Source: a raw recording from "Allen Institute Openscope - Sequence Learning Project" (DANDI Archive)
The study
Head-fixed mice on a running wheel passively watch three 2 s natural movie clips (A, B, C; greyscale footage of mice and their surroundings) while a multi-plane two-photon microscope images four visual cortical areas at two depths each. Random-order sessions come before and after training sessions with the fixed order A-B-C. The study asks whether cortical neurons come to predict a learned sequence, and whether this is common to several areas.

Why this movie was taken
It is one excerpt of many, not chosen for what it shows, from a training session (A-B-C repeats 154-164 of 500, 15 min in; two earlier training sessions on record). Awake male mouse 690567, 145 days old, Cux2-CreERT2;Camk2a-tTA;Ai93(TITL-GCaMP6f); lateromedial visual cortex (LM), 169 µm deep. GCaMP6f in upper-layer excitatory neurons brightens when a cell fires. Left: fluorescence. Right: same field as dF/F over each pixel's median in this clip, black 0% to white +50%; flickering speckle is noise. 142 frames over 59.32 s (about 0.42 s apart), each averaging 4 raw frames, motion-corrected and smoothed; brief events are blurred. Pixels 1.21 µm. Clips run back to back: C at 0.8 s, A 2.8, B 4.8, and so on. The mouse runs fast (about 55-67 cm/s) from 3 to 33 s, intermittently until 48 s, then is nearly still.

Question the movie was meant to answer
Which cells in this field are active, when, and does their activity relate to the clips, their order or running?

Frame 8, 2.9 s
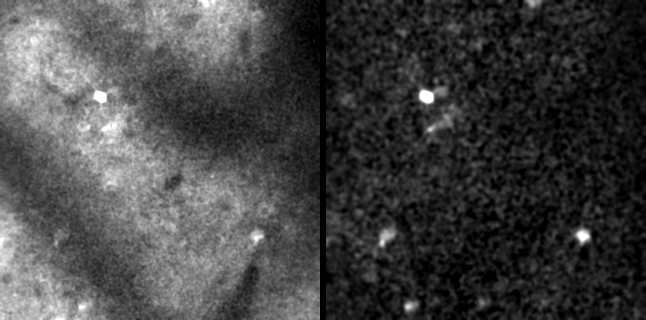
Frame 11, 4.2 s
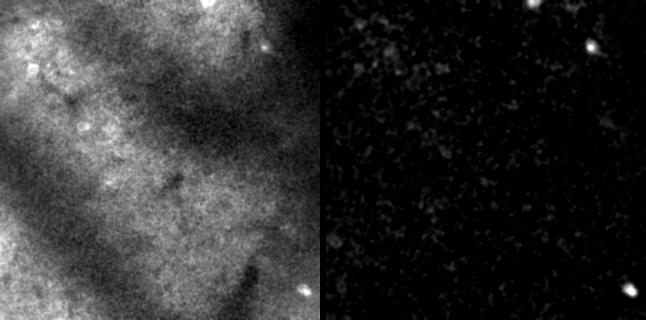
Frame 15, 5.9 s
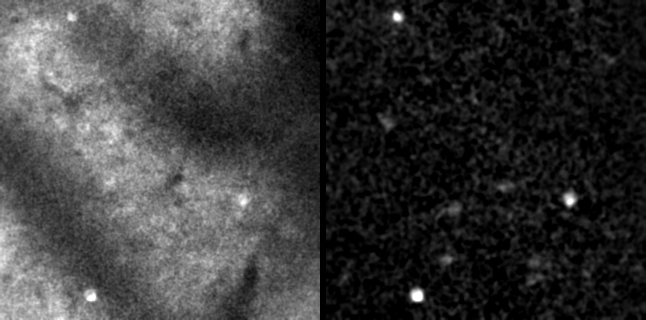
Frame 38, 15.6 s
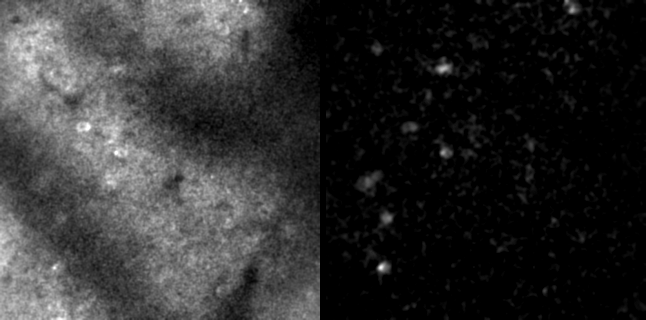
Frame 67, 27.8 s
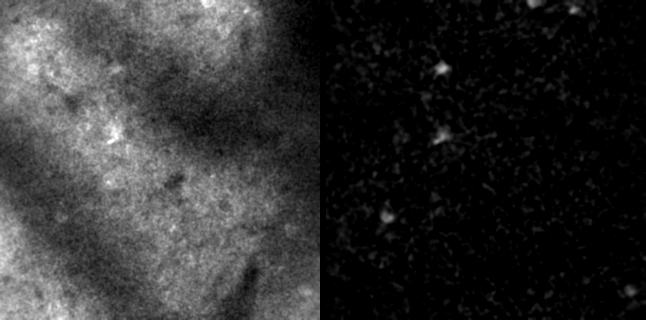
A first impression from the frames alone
Early-A, late-A and B neurons occupy different parts of the LM field, as if activity crosses the tissue during clip A. Seen: about 0.6-1.1 s into A (3.4, 15.6, 27.8, 45.4 s) most active somata cluster on one side of the field. About 1.4 s into A (4.2, 10.1 s) the two strongest cells lie at the opposite edge. Most B cells (0.0, 11.8 s) lie near the small vessel and beyond it. Known: LM is retinotopic and compact, so a field about 300 µm wide should span a sizeable part of visual space. Inference: preferred moment may partly map onto space because something in the clip moves across the visual field, so the repeating sequence could be partly a retinotopic sweep. The notes call the moments scattered and do not test position. There are exceptions, such as the rest-preferring late-A cell on the early-A side, and vessel shadows bias where cells can be seen.

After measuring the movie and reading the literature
Background glow changes side during one clip
In one mouse, while one short film clip plays, the diffuse glow between cells in a 0.35 mm patch of visual cortex is relatively stronger first on one side and then on the other, in 26 of 27 showings over three days, including a day with random clip order, while the bright cells themselves follow this layout only loosely.

The reader saw early-A, late-A and B cells in different parts of an LM field and suggested that activity crosses the tissue because something in the clip crosses the visual field.

The decisive test of the cause, receptive fields compared with clip content, cannot be run here. The test the reader proposed for the observation, position against preferred moment over all cells, came out null (47 sites). Nine early-A cells lie on average 98 um from 20 B cells along the best of four axes (p=0.018, uncorrected), and five late-A cells split 3 to 2 between the two sides.

The tissue between the cells tells a clearer story. With active spots masked, the remaining neuropil pattern repeats between odd and even cycles. During clip A the upper part of the picture loses to the lower part within about a second. Without any removal of the field-wide signal this happens in 10 of 10 presentations, not consistently in B (5/9), and reversed in C. Motion, gain and vessel controls do not remove it. It weakens in the last two presentations, when the mouse is still.

Two other movies show the same mouse and field. Main-movie maps assign 42 of 49 single presentations there to the right clip, though clip C in random order only 3 of 6. The clip-A change occurs in 8/9 and 8/8, against 4/9 for grey. With the common signal removed, day 141 gives only 7/9. The random session came before training, with the mouse still and with varied preceding items, so neither learned order nor running is needed. Some split-half map tests within sessions fall short for B or C.

Cells match the neuropil around them modestly (r about 0.2-0.3). Optical mixing may add to this; surrounding tiles lower it to 0.19.

Averaging four raw frames (0.42 s) blurs timing but cannot create a side that depends on the clip. The minute-long excerpt limits clip counts to 6-10 per session. The authors' motion correction leaves <=0.25 px.

Seen: a clip-specific change of side in one field of one mouse. The hot spot jumps more than it glides, so a steady sweep is unlikely. Inferred: coarse retinotopy seen through pooled processes, with scattered cells; a feature map remains possible. Of three other animals, PM shows clip-locked maps for A and B, two AM movies none.

The record does not report this and no dataset paper was found. Nearest is PMC8242089: raw two-photon pixels in V1 form clear retinotopic maps, neuropil less scattered than cells. New here is only the within-clip time course in LM. Its use is as a caution: cortical position may contribute to response timing in a sequence study.

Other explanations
1. Chance grouping of sparse cells (for the soma picture). For: all general tests null, late-A cells on both sides. Against: early-A/B offset has the same sign on the other days (-104 px, p=0.04, n=4 vs 9; -166 px, only 2 early-A cells). About 40%.
2. Brain motion or vessel edges. Against: shifts <=0.25 px, 3% of residual, survives brightness controls. About 3%.
3. Light leak, unequal gain or the common-signal removal. Removal forces tiles to sum to about zero, so it could create opposite sides. Against: the change is there without it, 26/27, and survives 1/gain regressors. About 3%.
4. Running, arousal or learned order. For: in the main movie the effect is larger in the running half and fades as the mouse stops, so size may depend on state. Against as cause: 8/8 in the still, random, pre-training session. As sole cause about 2%.
5. Feature map (direction, spatial frequency) instead of retinotopy. Cannot be tested here. About 20%.
6. Travelling wave triggered by clip onset. Against: clips A, B and C give different maps. About 4%.
7. Blood-volume change. Against: fast, clip-specific, survives dropping dim vessel tiles; not measured directly. About 3%.

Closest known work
PMC8242089 (opened by passages), nearest: two-photon imaging of mouse V1; pixels of smoothed raw images (cells plus neuropil) form clear retinotopic maps, and neuropil maps are generally less scattered than single-cell maps; LM cells were imaged for receptive-field size. Same: coarse map clearer in neuropil than in cells. Left as new: a clip-specific time course within one LM field that repeats across days and clip orders.
PMC7366664 (opened by passages): widefield pixel responses to repeated natural movies are reliable, with retinotopic differences in motion responses within areas. Differs: widefield scale, no within-LM time course.
PMC5519560 (opened by passages): V1 neuropil is more reliable than neighbouring somata and changes slowly with distance. Differs: gratings, no clip-locked map.
PMC5370321 (abstract only): retinotopically biased, locally intermingled colour coding in V1; same arrangement, different feature.
PMC8397750 (abstract only): sparse movie episodes stable in time across weeks in V1; no spatial layout in the abstract.
PMC10256723 (abstract only): network model of waves over a visual map; theory only.

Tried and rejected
- First segmentation without background subtraction gave 234 of 239 'locked' sites because the field-wide rhythm is in every pixel; discarded.
- Brightness-uncorrected neuropil residuals (odd-even r=0.92) largely showed vessel shadows; replaced by gain-normalised maps.
- First cross-session comparison kept 19 tiles because the mask scale differed; repeated with 72.
- A circular-shift null kept the periodicity and rejected nearly all cells in the fixed-order movies; main and day-141 results of a check should be ignored. Replaced by per-cycle rotation.
- The slope windows were chosen after seeing the main movie; the other two sessions are the test.
- Tested and not supported: nearest-neighbour clustering of cells; a steady sweep.

